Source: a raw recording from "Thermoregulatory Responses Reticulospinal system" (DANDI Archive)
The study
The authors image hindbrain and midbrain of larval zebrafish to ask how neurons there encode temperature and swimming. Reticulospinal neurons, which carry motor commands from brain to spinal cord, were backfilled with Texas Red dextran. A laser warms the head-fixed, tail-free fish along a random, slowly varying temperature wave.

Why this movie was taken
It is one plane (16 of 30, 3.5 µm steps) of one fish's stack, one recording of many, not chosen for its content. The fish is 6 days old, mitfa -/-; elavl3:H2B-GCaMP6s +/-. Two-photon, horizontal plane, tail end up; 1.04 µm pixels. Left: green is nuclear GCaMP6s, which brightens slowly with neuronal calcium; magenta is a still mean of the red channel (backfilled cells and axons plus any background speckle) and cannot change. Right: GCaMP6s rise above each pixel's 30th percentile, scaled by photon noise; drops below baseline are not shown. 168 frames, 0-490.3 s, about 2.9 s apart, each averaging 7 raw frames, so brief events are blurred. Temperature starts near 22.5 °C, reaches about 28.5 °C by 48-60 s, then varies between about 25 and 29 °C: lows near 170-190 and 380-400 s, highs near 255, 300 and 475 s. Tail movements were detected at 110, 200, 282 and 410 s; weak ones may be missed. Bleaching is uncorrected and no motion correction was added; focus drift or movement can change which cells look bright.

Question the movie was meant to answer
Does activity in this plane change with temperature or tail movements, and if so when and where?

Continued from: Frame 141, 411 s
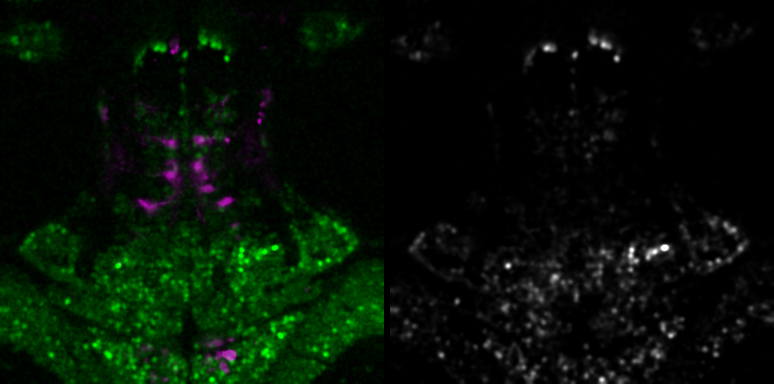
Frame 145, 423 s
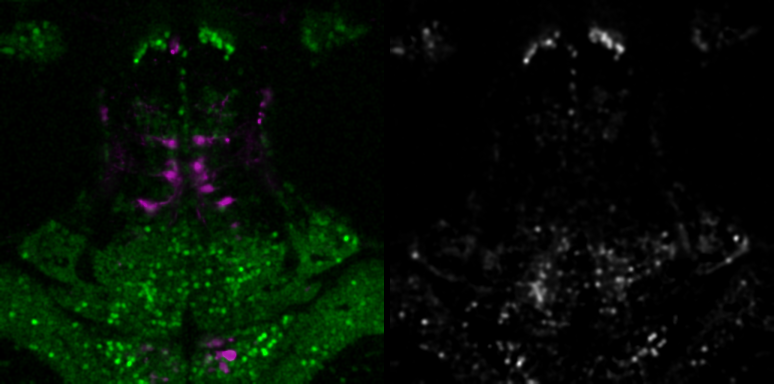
After the swim, the rostral hindbrain and midbrain do not hold a sustained response; the signal decays over about 9 s. The typical responding nucleus keeps about three-quarters of its rise at 414 s, a third at 417 s and a sixth at 420 s, with most nuclei staying in place, as draining calcium would. The bright row in one column and the strong nucleus in the other dim at 414 s and are gone by 417 s, while a cluster more medially in the row's column, also lit by the swim, lasts longer. The brain does not return to its earlier position: the tissue settles at a slightly different depth, so some change of nuclei is refocusing.

The caudal-most group on the row's side strengthens, peaking around 417 s, while its partner weakens; by 423 s the partner's lateral arm recovers. This could be a post-swim left-right bias, but the groups' outlines also change at 423 s. The midline cell fades after 414 s.

Medial column signal persists as warming resumes, so it does not yet track temperature closely. Two nuclei at one triangular group's lateral tip stand out from 420 s. One nucleus overlapping a faint backfilled profile in the rostral cluster is about twice its usual brightness at 417-420 s, a weak candidate for reticulospinal activity; the other backfilled neurons show no clear response.

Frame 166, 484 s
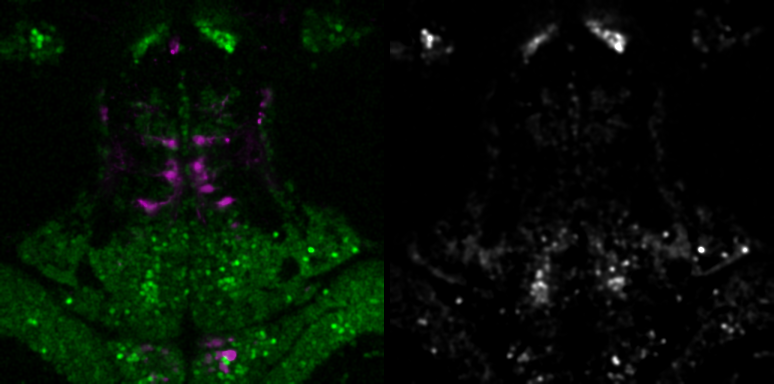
The medial-column neurons keep their signal through the whole rise to the roughly 475 s peak, and both columns are compact and bright at 484 s. This argues against a cool preference; cells brought in by drift and staying in the plane, or sustained activity, fit better. The caudal-most groups also stay bright in the warmth, with one side strengthening by 476 s, so cooling is not what makes them visible.

Isolated cells act separately. One probable tectal neuron is bright at 435 s, weak at 443 s, bright again at 452-464 s and faint by 476 s, suggesting repeated firing. In one triangular lateral group, a single nucleus lights from 461 to about 479 s, near peak warmth, then gives way to different nuclei at 484 s. A few heat-responsive cells are possible, but the caudal groups change shape at 482-484 s as well, suggesting movement.

At 484 s, a bright nucleus overlaps the edge of the rostral backfilled cluster, probably the medial longitudinal fasciculus nucleus. It sits partly between labelled somata, so it could be reticulospinal or an unlabelled neighbour shifting into the plane.

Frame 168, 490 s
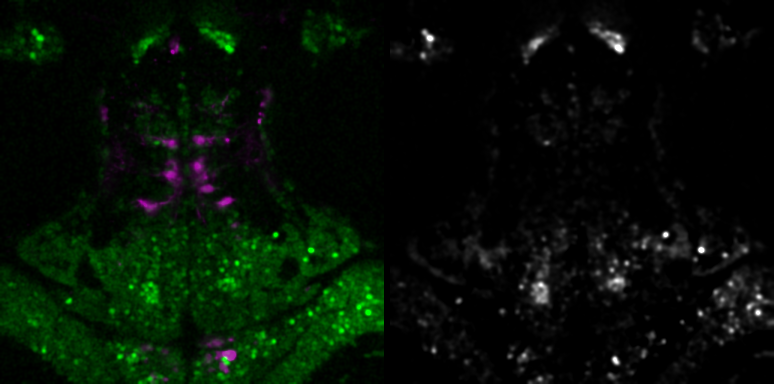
A large one-sided ensemble, probably tectal, fires just as the recording ends, a few samples after the roughly 475 s temperature peak. Between 487 and 490 s, many nuclei at one lateral edge light up and their surroundings brighten, while the opposite edge stays sparse. The nuclei already bright there and the nearby triangular group keep their places, so real calcium entry fits best, although tissue edges shift slightly. Similar bursts came during both warming and cooling without a logged swim, which favours spontaneous or sensory drive over temperature.

A nucleus beside the dark gap medial to the same triangular group brightens steadily from 484 s, while one at the group's lateral tip fades by 490 s; neighbours hold steady. The medial columns and caudal-most groups remain bright.

The nucleus overlapping the rostral backfilled cluster stays bright for all three samples, so it is not a one-sample flicker, but its reticulospinal identity remains unproven. Overall, this plane shows local ensembles and brief swim-linked responses more clearly than temperature tuning.

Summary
The hindbrain and midbrain convert sensory signals, including heat, into swim commands carried by reticulospinal neurons. Nuclear GCaMP6s reports recent firing, smeared over seconds. Signal was widespread at 0 s and fell within about 6 s, before the fish had warmed by 1 °C. Its pattern resembles the later swim responses, and three other fish in this dataset do not start bright, so it is probably calcium from a movement just before recording, mixed with settling.

Each logged swim was followed by a bilateral rise (peaks at 112, 203, 285-288 and 411 s) that faded largely in place over about 6-9 s. Probable tectal ensembles fired brief, mostly one-sided bursts (120, 211, 235, 258-267, 338-344, 358-361, 370, 402 and 490 s) without closely matching swims. Two caudal hindbrain mirror groups fired at different times.

From about 260 s the plane drifted steadily. Caudal-most arcs and medial columns brightened in step with this drift, so they probably came into view, and the paired groups beside the backfilled clusters went out of it; their near-silence at 411 s is no fair test. The flanking triangular groups are continuous with the brain, so they are probably lateral rostral hindbrain or cerebellum, not trigeminal ganglia.

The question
Yes for swimming, not clearly for temperature. Swims recruited rostral columns and triangular groups each time, and paired lateral groups strongly at 112 and 282-288 s. The brain also moved, most at 112 s, but the nuclei dimmed in place at the same rate as tectal bursts without swims, so calcium explains most of it. One compact midbrain group rose at 279 s, one sample before a swim. Medial backfilled somata never responded convincingly; a backfilled profile in a small caudal lateral pair brightened at 112-115 and 285-288 s, and a nucleus overlapping the rostral cluster at 417-420 s, both only candidates.

No population followed temperature: the brightest nuclei gained about 8-10% around the first peak but not consistently at later ones. A few single nuclei rose with warmth between 132 and 255 s, more than when tested against other fishes' temperature waves, but over one slow cycle only, so this is weak evidence.

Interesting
1. Tectal bursts on separate sides could be spontaneous assemblies, which occur in larval tectum without visual input and after eye removal (PMC6021757), or responses to stray light. Confidence is fairly high that they are real calcium, low on cause. Imaging in darkness, after eye removal and with faster sampling would test this.

2. Paired groups beside the backfilled clusters brighten together at 112 and 282-288 s. They could carry motor commands, feedback or arousal. Confidence is moderate to high that they are active around swims, low on role. A co-expressed red nuclear reference, plus imaging during paralysed fictive swimming, would separate calcium from movement and feedback.

3. The caudal mirror groups fired on one side (9, 47, 252, 367 s) or the other (23, 53, 79, 100, 129, 335, 382 s), switching sides quickly at 47-53 s. They might belong to a gaze or turning circuit like the hindbrain oscillator that alternates saccades (PMC5608914). Confidence is fairly high in one-sided firing, low in regular alternation or eye control. Volumetric imaging with eye and tail tracking would test it.

